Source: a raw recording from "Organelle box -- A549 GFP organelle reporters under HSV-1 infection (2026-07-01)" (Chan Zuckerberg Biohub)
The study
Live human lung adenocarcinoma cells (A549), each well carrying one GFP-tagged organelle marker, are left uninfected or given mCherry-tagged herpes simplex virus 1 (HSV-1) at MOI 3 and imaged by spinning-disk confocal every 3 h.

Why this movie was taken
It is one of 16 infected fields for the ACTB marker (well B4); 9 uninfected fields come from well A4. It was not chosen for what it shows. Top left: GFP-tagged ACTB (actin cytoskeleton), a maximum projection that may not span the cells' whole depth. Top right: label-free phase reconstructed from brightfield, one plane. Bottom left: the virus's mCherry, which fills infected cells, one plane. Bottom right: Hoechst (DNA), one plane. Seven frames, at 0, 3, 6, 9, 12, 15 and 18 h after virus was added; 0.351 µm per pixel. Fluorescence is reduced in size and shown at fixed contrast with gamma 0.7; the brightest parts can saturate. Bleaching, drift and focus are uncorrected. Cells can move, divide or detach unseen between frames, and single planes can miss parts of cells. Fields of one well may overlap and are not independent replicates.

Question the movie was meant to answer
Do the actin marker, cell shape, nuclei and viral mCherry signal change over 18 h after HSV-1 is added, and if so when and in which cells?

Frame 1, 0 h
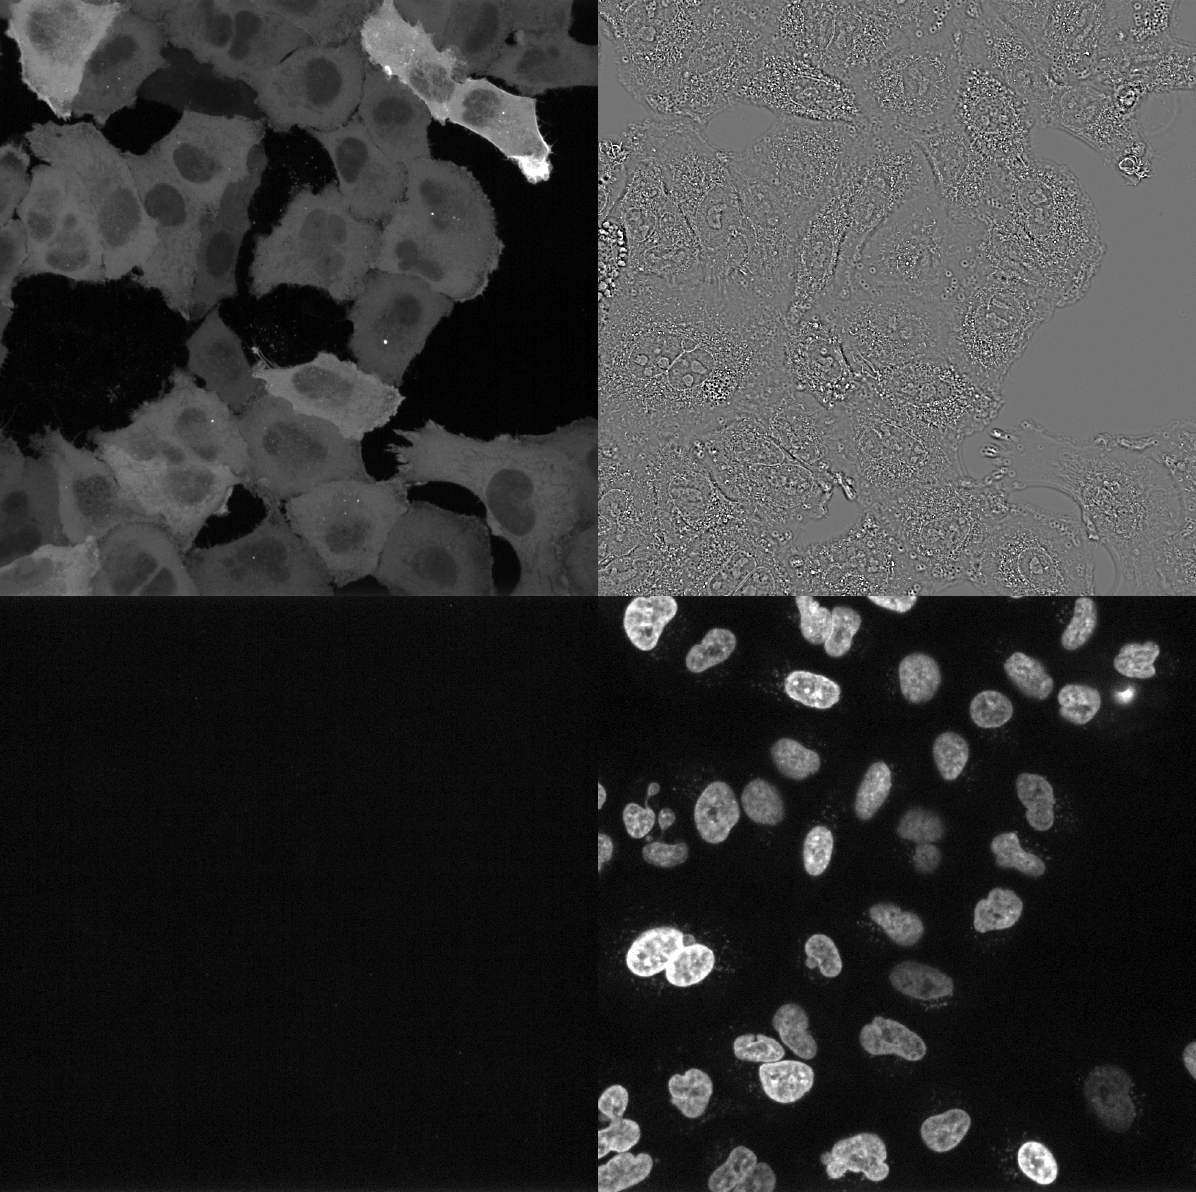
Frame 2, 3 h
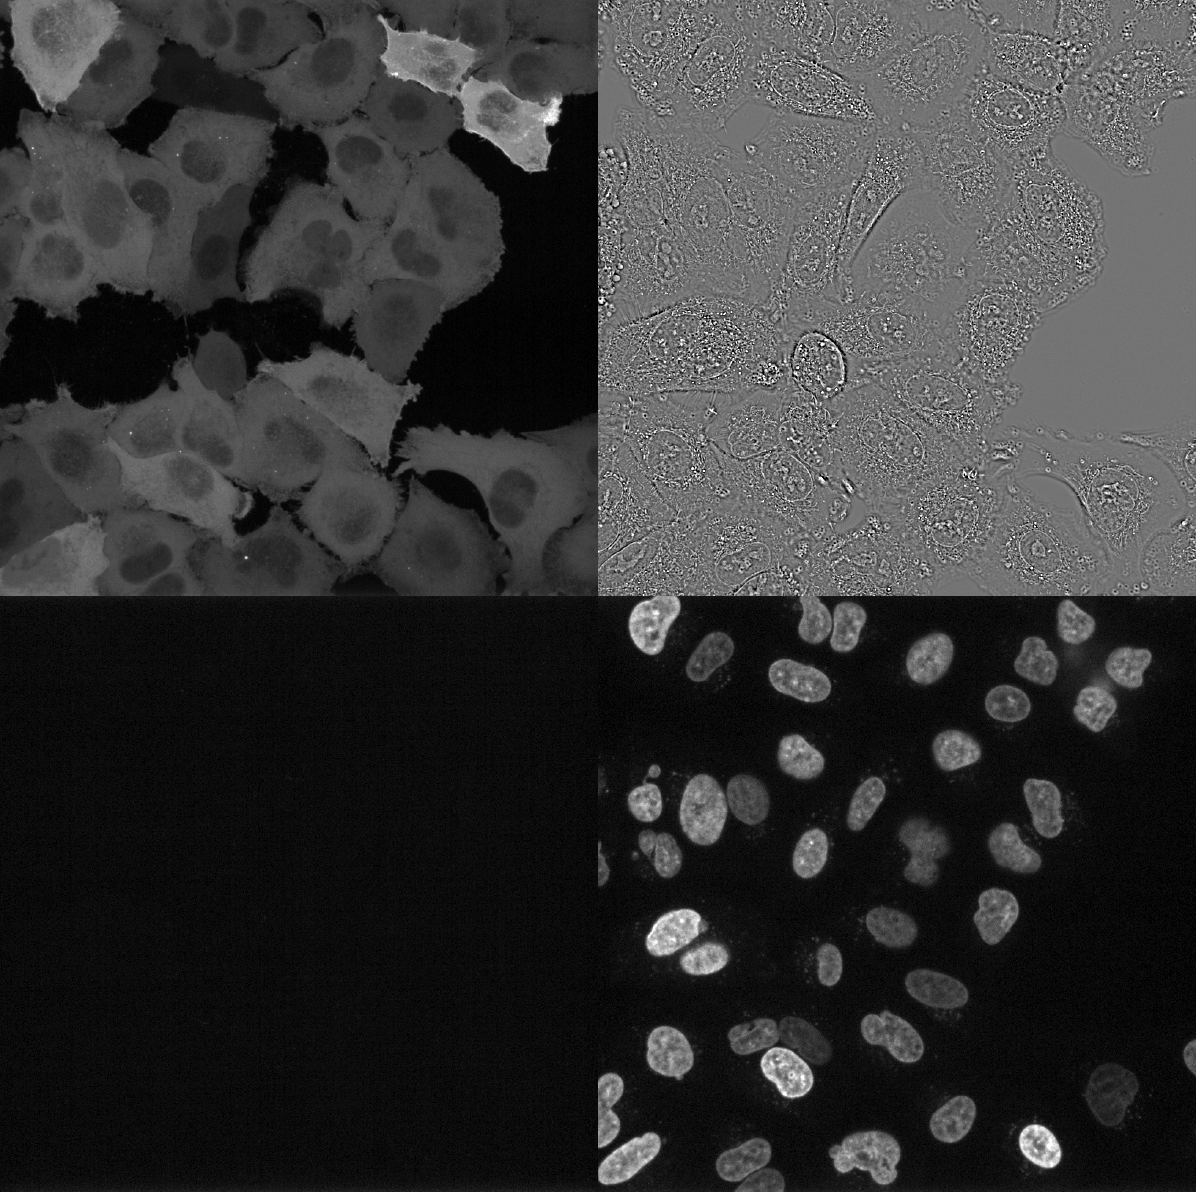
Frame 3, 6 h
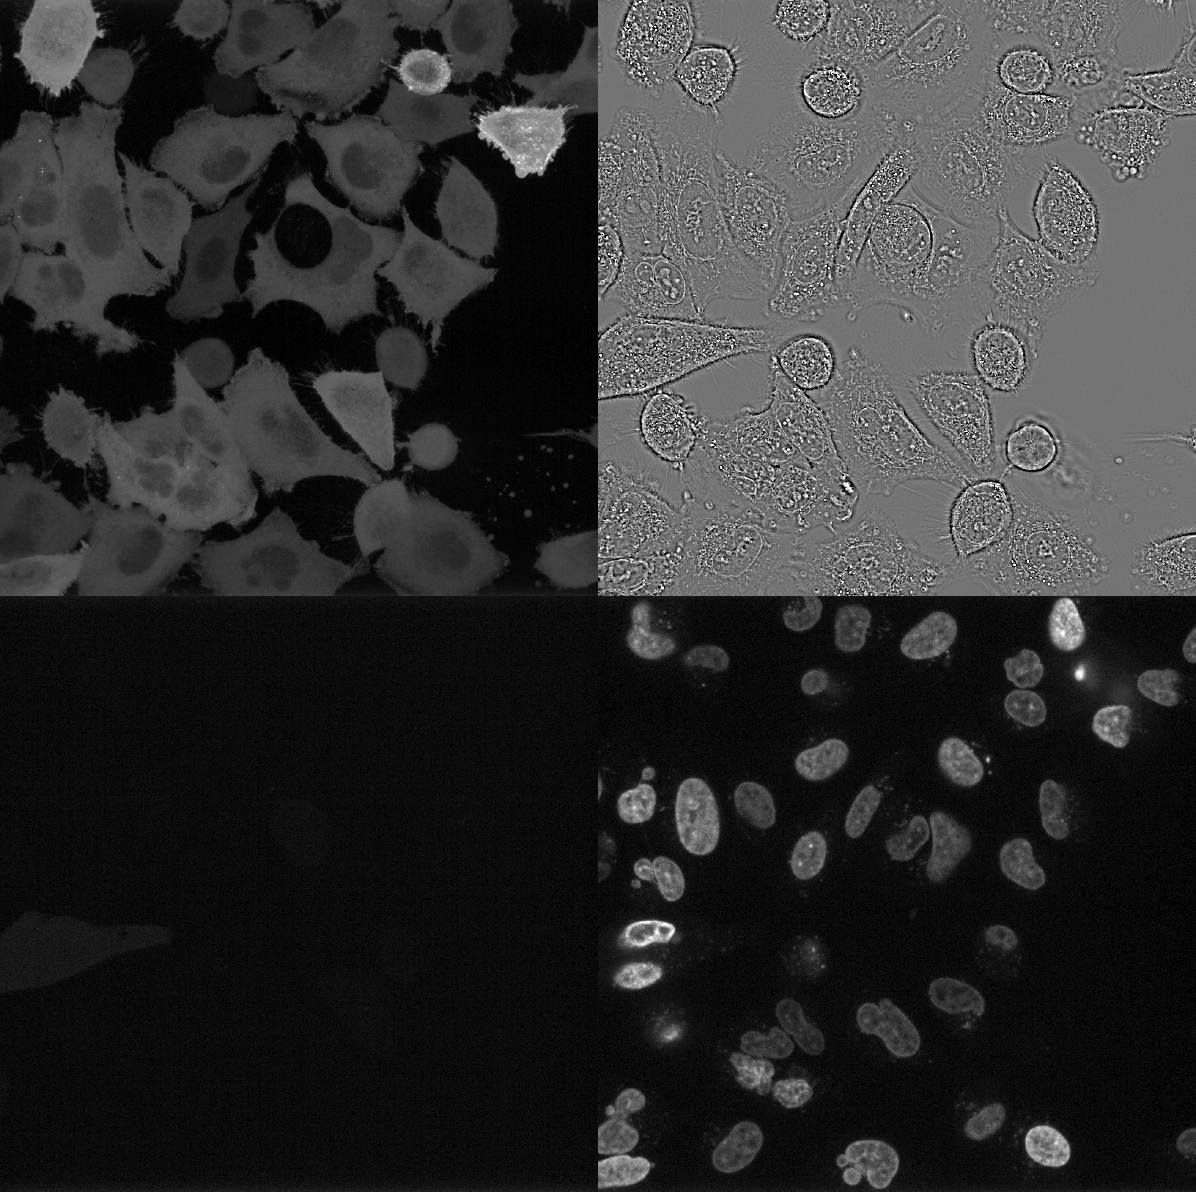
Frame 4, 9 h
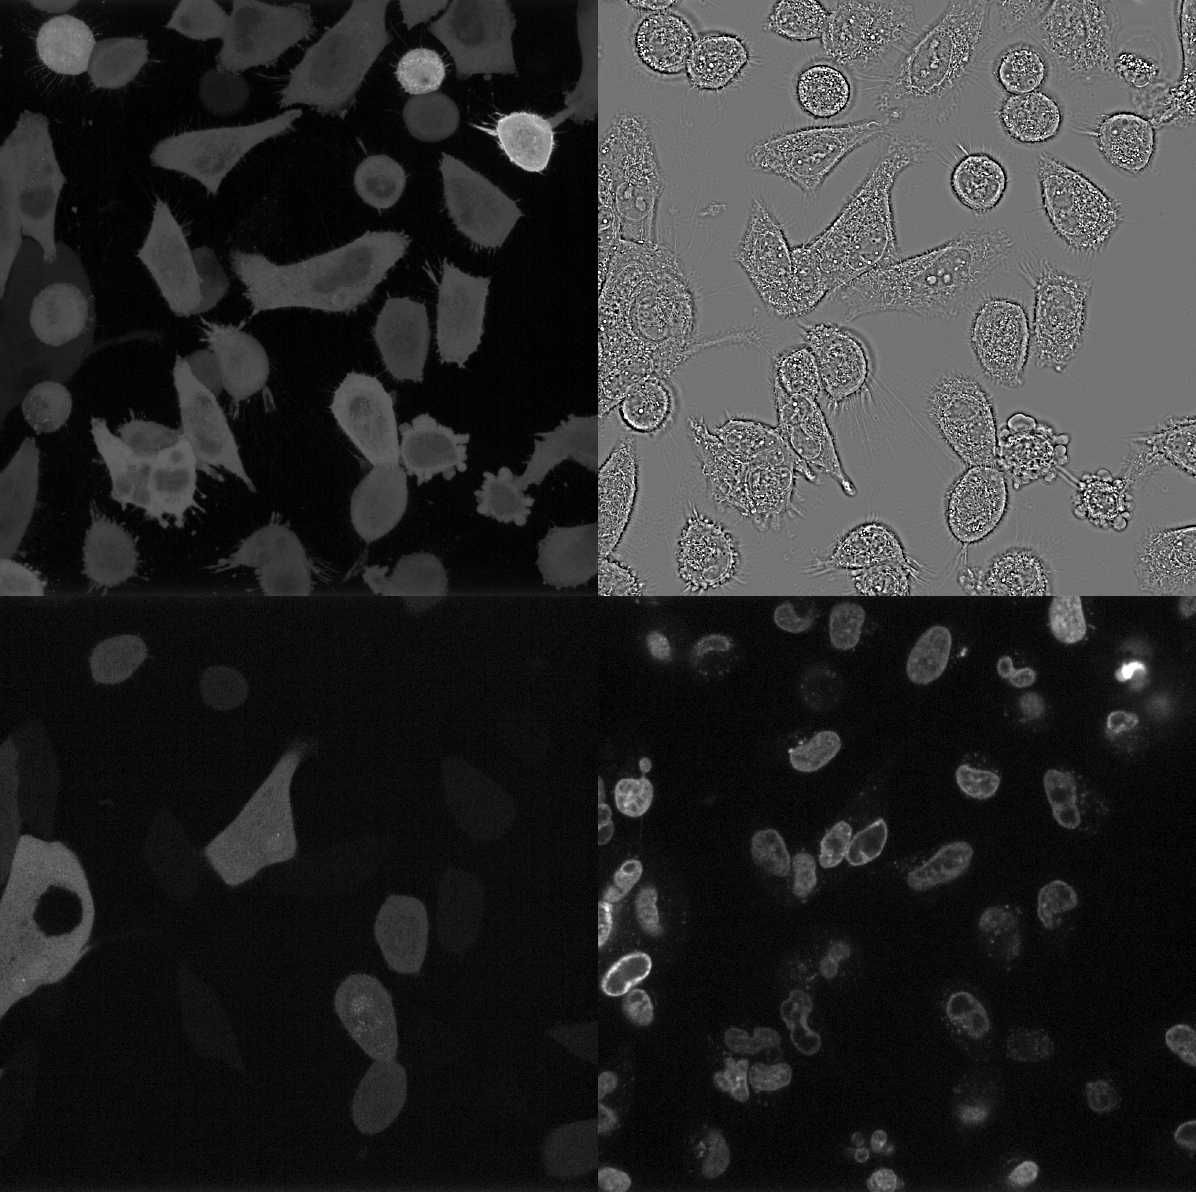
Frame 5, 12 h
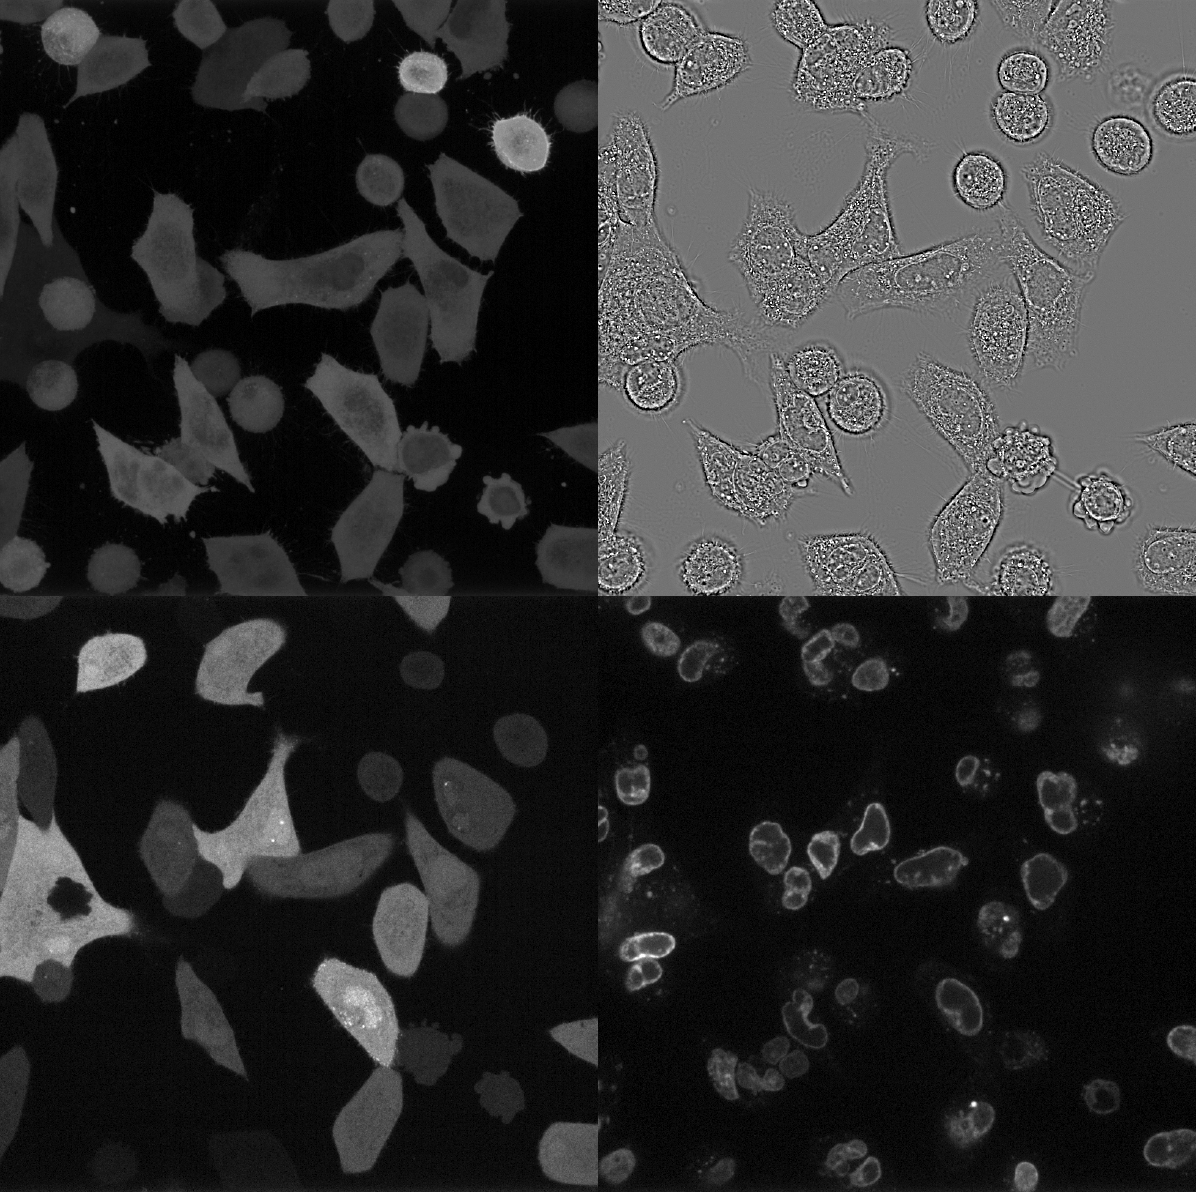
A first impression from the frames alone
Most cells contract before their own viral reporter is detectable. Seen: between 3 and 6 h many cells shrink or round and gaps widen, while mCherry is clear in only one cell and faint in another. Contraction continues at 9 h, including in cells with little or no mCherry. According to the earlier notes, uninfected fields fill in over the same hours. Known: mCherry needs time to accumulate and mature, and HSV-1 early proteins can alter the cytoskeleton and adhesion. Inference: adhesion is lost through early viral proteins, entry signalling, or something in the inoculum acting on cells that are not yet expressing. The near-synchronous contraction contrasts with the staggered mCherry onset and leans toward a shared or very early trigger.

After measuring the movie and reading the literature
Infected cells can contract before their reporter shows
In three fields of one well given herpes virus, areas with no detectable viral red reporter were already losing cell cover between 3 and 6 hours while three uninfected fields filled in, most likely because the reporter becomes visible a few hours after infection has begun to change the cell.

What could not be tested comes first. No mock inoculum, inactivated virus, immediate-early stain or finer time step exists, so the cause of the contraction is open. 'Most cells' is also not shown: of tracked cells still reporter-negative at 6 h, 22 of 45 had shrunk by more than 20%, and only 5 of 17 in the main movie, against 6 of 39 uninfected cells. Unpaired cell areas do not differ (p=0.32).

What is seen is at field level, in three of three infected fields and none of three uninfected ones, one well each. Between 3 and 6 h infected fields give up 17-33% of their ground and uninfected fields under 1%. Cover per nucleus falls by 9 h only in the infected well. Images show edges pulling in, retraction fibres and rounding. In areas more than 14 µm from any detectable mCherry, both GFP and phase cover fall by 6 h in all three infected fields, at every threshold tried. Only 10 of 68 interior objects are reporter-positive then, rising to 46 of 71 at 9 h and 70 of 70 at 18 h.

Could processing produce this? GFP is a maximum projection and display is gamma-compressed, but single-plane phase agrees and GFP thresholds do not matter; dimming and drift are therefore poor explanations. The single mCherry plane could hide weak signal in very flat cells, delaying detection, although weak positives are visible in flat and round cells. Three-hour sampling hides order within an interval.

The ordinary reading is preferred (about 75%, inferred): infected cells contract early and the reporter lags. Of the 22 shrunken negative cells, 15 turned positive in their own track, 14 of them by 9 h; 7 tracks were lost. The lag shown is thus mostly one frame. Fields losing more ground also had more reporter, but that is three fields. Against a shared per-cell clock, shrinkage at 6 h did not predict onset (rho 0.08, p=0.65), and chromatin margination was not visible at 6 h. A synchronous common trigger is neither supported nor excluded.

Rounding is a known HSV-1 effect, and reporter onset staggered by hours is published; PMC5671993 is the nearest paper I opened. What remains new is the relative timing in A549 cells with this reporter. The useful caution, within these three fields, is that mCherry-negative at 6 h does not show that a cell is uninfected or unaffected.

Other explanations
1. Entry- or virion-driven contraction without new viral expression: about 10%. For: reporter-free areas contract; 6 h shrinkage does not track onset. Against: little net loss from 0 to 3 h (+5, -0.5, -3 points), though controls gained 6-12 points in that time, so a small early effect is possible.
2. Soluble or toxic inoculum component acting on all cells: about 6%. For: field-wide; no correlation with onset. Against: neighbours differ and some cells stay spread at 6-9 h or respread later (B4_8). No mock inoculum.
3. Well difference, handling or phototoxicity: about 5%. Control wells imaged at the same intervals fill in, but there is one well per condition.
4. Detection artefact (thin cells or the single mCherry plane hide signal): about 4%. Against: weak positives visible in round and flat cells; round negative cells appear as dark holes in brighter ones. It may still delay detection in very flat cells.
The reader's lean to a near-synchronous shared trigger is not supported: contraction spans 3-9 h and 3 h sampling cannot resolve synchrony. It is not excluded either.

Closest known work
Nearest: PMC5671993 (opened in passages): live single-cell HSV-1 mCherry at MOI 5 in Vero; onset varies by more than 3 h between cells, earliest 68 min. Same: staggered reporter onset. Differs: CMV-driven nuclear mCherry; passages read do not time cell shape.
PMC10317221 (opened in passages): rounding and loss of contacts are classical HSV-1 CPE; a VP22-null virus with late translational shutoff spreads in fibroblasts without CPE at 20 h. Differs: links CPE to late proteins; no 3-6 h shape-versus-reporter timing.
PMC10385634 (opened in passages): ICP4-linked Rap1b activation from 6 hpi and actin remodelling in corneal cells. Differs: protrusions and stress fibres, not area loss.
PMC8500954 (opened in passages): HSV-1 raises active RhoA and stress fibres in trabecular meshwork cells; fixed.
PMC3698045 (opened in passages): HSV-1 GFP-UL46 in A549; differences at 12 and 24 h, data not shown.
PMC5086611, PMC7694389 (not opened): US3 kinase reorganises actin.
Left as new: only the timing of A549 cover loss relative to this reporter, at 3 h resolution, one well.

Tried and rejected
Hoechst ring index as an earlier infection marker: about 1.0 at 6 h in infected and control, 1.14 at 12 h, 1.23 at 18 h; not informative at 6 h.
Apparent gradient of 6 h area with onset (401, 512, 680, 824 µm²; last group n=1): not upheld by within-field permutation (rho 0.12, p=0.51, n=37).
Reporter-positive cells smaller at 6 h (362 vs 578 µm², n=10 and 58, p=0.06): suggestive only.
Share of small cells (<400 µm²): 31% of negatives at 6 h vs 26% at 3 h and 35% in controls: no difference.
Area vs mCherry at 12 or 18 h: none.
Cover by distance at 9 h not used: ground far from positives is biased to empty. A milder form of this bias may affect 6 h.

